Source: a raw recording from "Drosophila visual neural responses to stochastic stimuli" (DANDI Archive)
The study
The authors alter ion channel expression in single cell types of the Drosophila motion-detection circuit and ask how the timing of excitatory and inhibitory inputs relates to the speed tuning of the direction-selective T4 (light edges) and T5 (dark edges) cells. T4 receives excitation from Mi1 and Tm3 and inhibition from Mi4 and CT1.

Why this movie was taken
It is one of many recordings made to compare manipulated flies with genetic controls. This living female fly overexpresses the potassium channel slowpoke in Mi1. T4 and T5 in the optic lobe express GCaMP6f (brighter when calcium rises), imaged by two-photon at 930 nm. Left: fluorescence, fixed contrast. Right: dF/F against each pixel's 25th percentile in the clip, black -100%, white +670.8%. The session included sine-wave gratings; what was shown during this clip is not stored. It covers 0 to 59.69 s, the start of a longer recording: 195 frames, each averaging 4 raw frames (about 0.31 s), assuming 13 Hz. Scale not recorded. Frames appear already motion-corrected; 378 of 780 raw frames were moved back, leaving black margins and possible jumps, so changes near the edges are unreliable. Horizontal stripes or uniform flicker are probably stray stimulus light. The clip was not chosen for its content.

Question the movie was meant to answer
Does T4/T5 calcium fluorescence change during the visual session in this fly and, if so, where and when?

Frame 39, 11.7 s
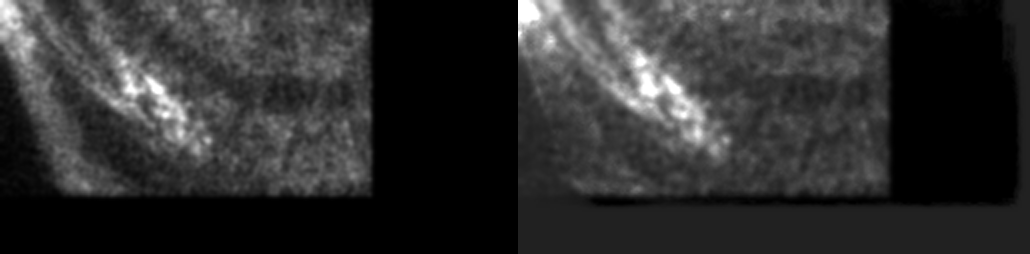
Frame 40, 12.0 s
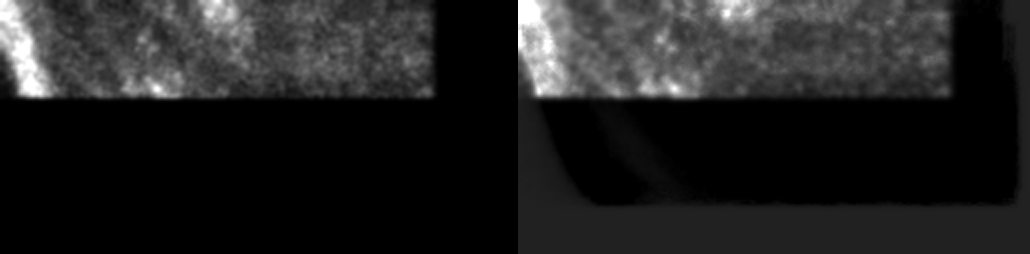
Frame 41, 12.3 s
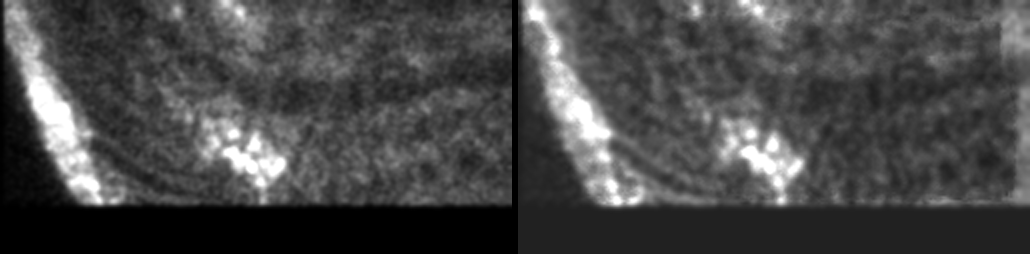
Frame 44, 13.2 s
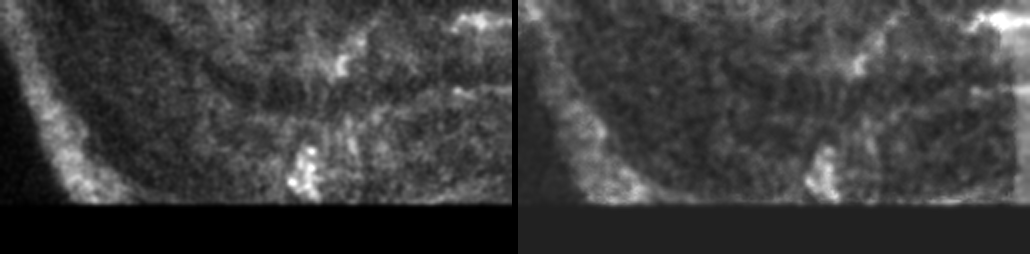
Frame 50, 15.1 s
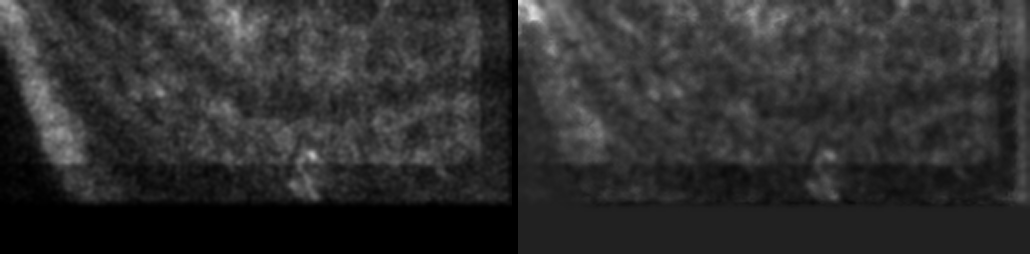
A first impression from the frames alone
The marginal band joins the first and third sweeps but not the second and fourth. Seen: the band brightens strongly with the sweep at 12 s and clearly with the one at 35 s, yet stays near its usual level at 24 s and 47 s while the arbor sweeps. Established: T4 dendrites lie in M10 and respond to light edges, whereas T5 has no dendrites there. Inference: the band is M10, and the sequence was a light then a dark edge in one direction, followed by the same pair in the other. If so, one plane separates T4 from T5 without a genetic split. It would also mean T4 still responds with extra slowpoke in Mi1, perhaps through Tm3.

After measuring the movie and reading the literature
Outer nerve band joins every second motion sweep
In all three flies where it could be measured, an outer band in the fly's motion-sensing tissue lights up strongly in the first and third of four activity waves and little or not at all in the second and fourth, which fits, but does not prove, a band made of the input branches of light-edge cells only.

Four waves of calcium activity cross this fly's arbor in a minute, and the separate outer band joins strongly in the first and third only. Relative to the seconds before each wave and to overall tissue brightness, the band changes by x2.50, 1.21, 1.59 and 0.93; windows between waves reach at most x1.40, while the brightest arbor rises at least x1.69 each time. The first response saturates the display, so it is underestimated, and the band-to-tissue ratio also wanders between waves, with peaks at 38 and 43.7 s. Image motion is severe, but the whole band is in view and aligned near both positive peaks.

The stronger evidence is repetition. Two genetic controls have a similar band and both repeat the pattern: x2.09, 1.23, 2.00, 0.92 and x2.67, 0.97, 1.75, 0.92. Together, 6 of 6 odd waves exceed the same fly's off-wave maximum; 5 of 6 even waves lie within its ordinary range and one is borderline. In the Mi1-driver control the arbor rises about fourfold in the even waves while the band stays flat, so weak stimulation does not explain the silence there. Three further movies cannot test the band; two show waves at matching times.

In 3 of 3 flies waves one and two run one way and waves three and four run the other, in a layer further in. That fits a fixed opening series of light and dark edges in opposite directions, read by oppositely tuned lobula plate layers. A fifth band-positive wave is clear in only 1 of 3 flies.

The first reader's inference is therefore probable, not shown. The polarity and T4-only or T5-only tests cannot be run with these data. A T5 band with reversed polarity survives as a rival, and no matching even-only structure was found. That T4 still responds with extra slowpoke in Mi1 would rest on one fly; a route through Tm3 is untested.

None of this is new biology. T4 dendrites in the proximal medulla responding to brightening, and T5 in the lobula to darkening, is stated in a paper I opened; separating the two dendrite fields by place in flies labelling both is published; opening sessions with moving light and dark edges is an established protocol. The source paper could not be read, so whether it describes such a probe is unchecked. What remains is a likely, unproven decoding of this dataset's unlabelled opening.

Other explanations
1. The band is T5 dendrites (lobula layer 1) and odd sweeps are dark edges. Not excluded by any measurement here. Against, by anatomy only: outer band beyond a dark gap with oblique fibres to the arbor, as expected of M10. About 10%.

2. Motion, focus, cropping, 4-frame averaging or display scaling. For: severe motion, frame 40 mostly cropped, S1 saturated, off-sweep ratio peaks at 38 and 43.7 s in this fly. Against: whole band aligned in frames 41-43 and 113-115; same pattern in two steadier controls. Averaging over 0.31 s blurs timing but cannot create an alternation over 10 s. About 1%.

3. Stray stimulus light or uniform flicker. Against: the rise survives division by tissue brightness, and a uniform flash would not leave the nearby arbor sweep local. About 1%.

4. Adaptation or weaker even stimuli. For: in the cac-RNAi control the arbor rises less in S2 than S1 and less in S4 than S3; the small S2 band rises in two flies would fit. Against: in the Mi1 control the arbor rises as much or more in S2 (x4.07 against x2.50) and nearly as much in S4 (x3.70 against x4.01), yet the band is flat. About 2%.

5. Even-sweep edges miss the band's part of visual space. Against: S1/S2 and S3/S4 share arbor path and direction. About 1%.

6. Spontaneous activity. Against: shared timing in 5 of 6 movies. Under 1%.

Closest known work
Nearest, PMC5737883 (opened by passages): T4 dendrites in the medulla and T5 dendrites in the lobula imaged in flies labelling both, isolated by placing regions on each neuropil (its Fig 11). Same: separation by place. Differs: one subtype (layer 3), phi and reverse-phi gratings rather than edges.

PMC5582866 (opened by passages): states that T4 dendrites lie in the most proximal medulla and respond to brightness increments, T5 dendrites lie in the lobula and respond to decrements, with four direction layers (citing Maisak 2013). It predicts this pattern; its recordings are in the lobula plate.

PMC13211874 (opened by passages): T4/T5 recordings always start with ON and OFF edges in four directions to select axon terminals. Same kind of opening; different lab, uses terminals.

PMC5047565 (opened by passages): direction layers of T4/T5 terminals; no M10 result in the passages read.

PMC4664581 (Fisher 2015): not available. Maisak 2013: not opened.

Left as new: only a reading of this dataset's unlabelled opening; no new biology.

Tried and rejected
Raw dF/F against a running 25th percentile made S4 appear band-positive in the main fly; set aside because tissue brightened from 44 s and the band fell relative to just before the sweep. A reciprocal even-only structure, expected if T5 dendrites are in view, was sought with odd-minus-even maps: only patches, no clean structure, in 0 of 3 flies. This is a failed prediction if the lobula is in the field, and uninformative if it is not. Oblique streaks in S2 and S4 were not identified. Arbor activity outside the four waves in this fly (about 22.5 s and 36-40 s, a check plot) is unexplained. Manipulated and control bands could not be compared as groups (1 against 2 flies). The off-sweep windows overlap and include the fifth wave, so they are a guide, not a significance test.

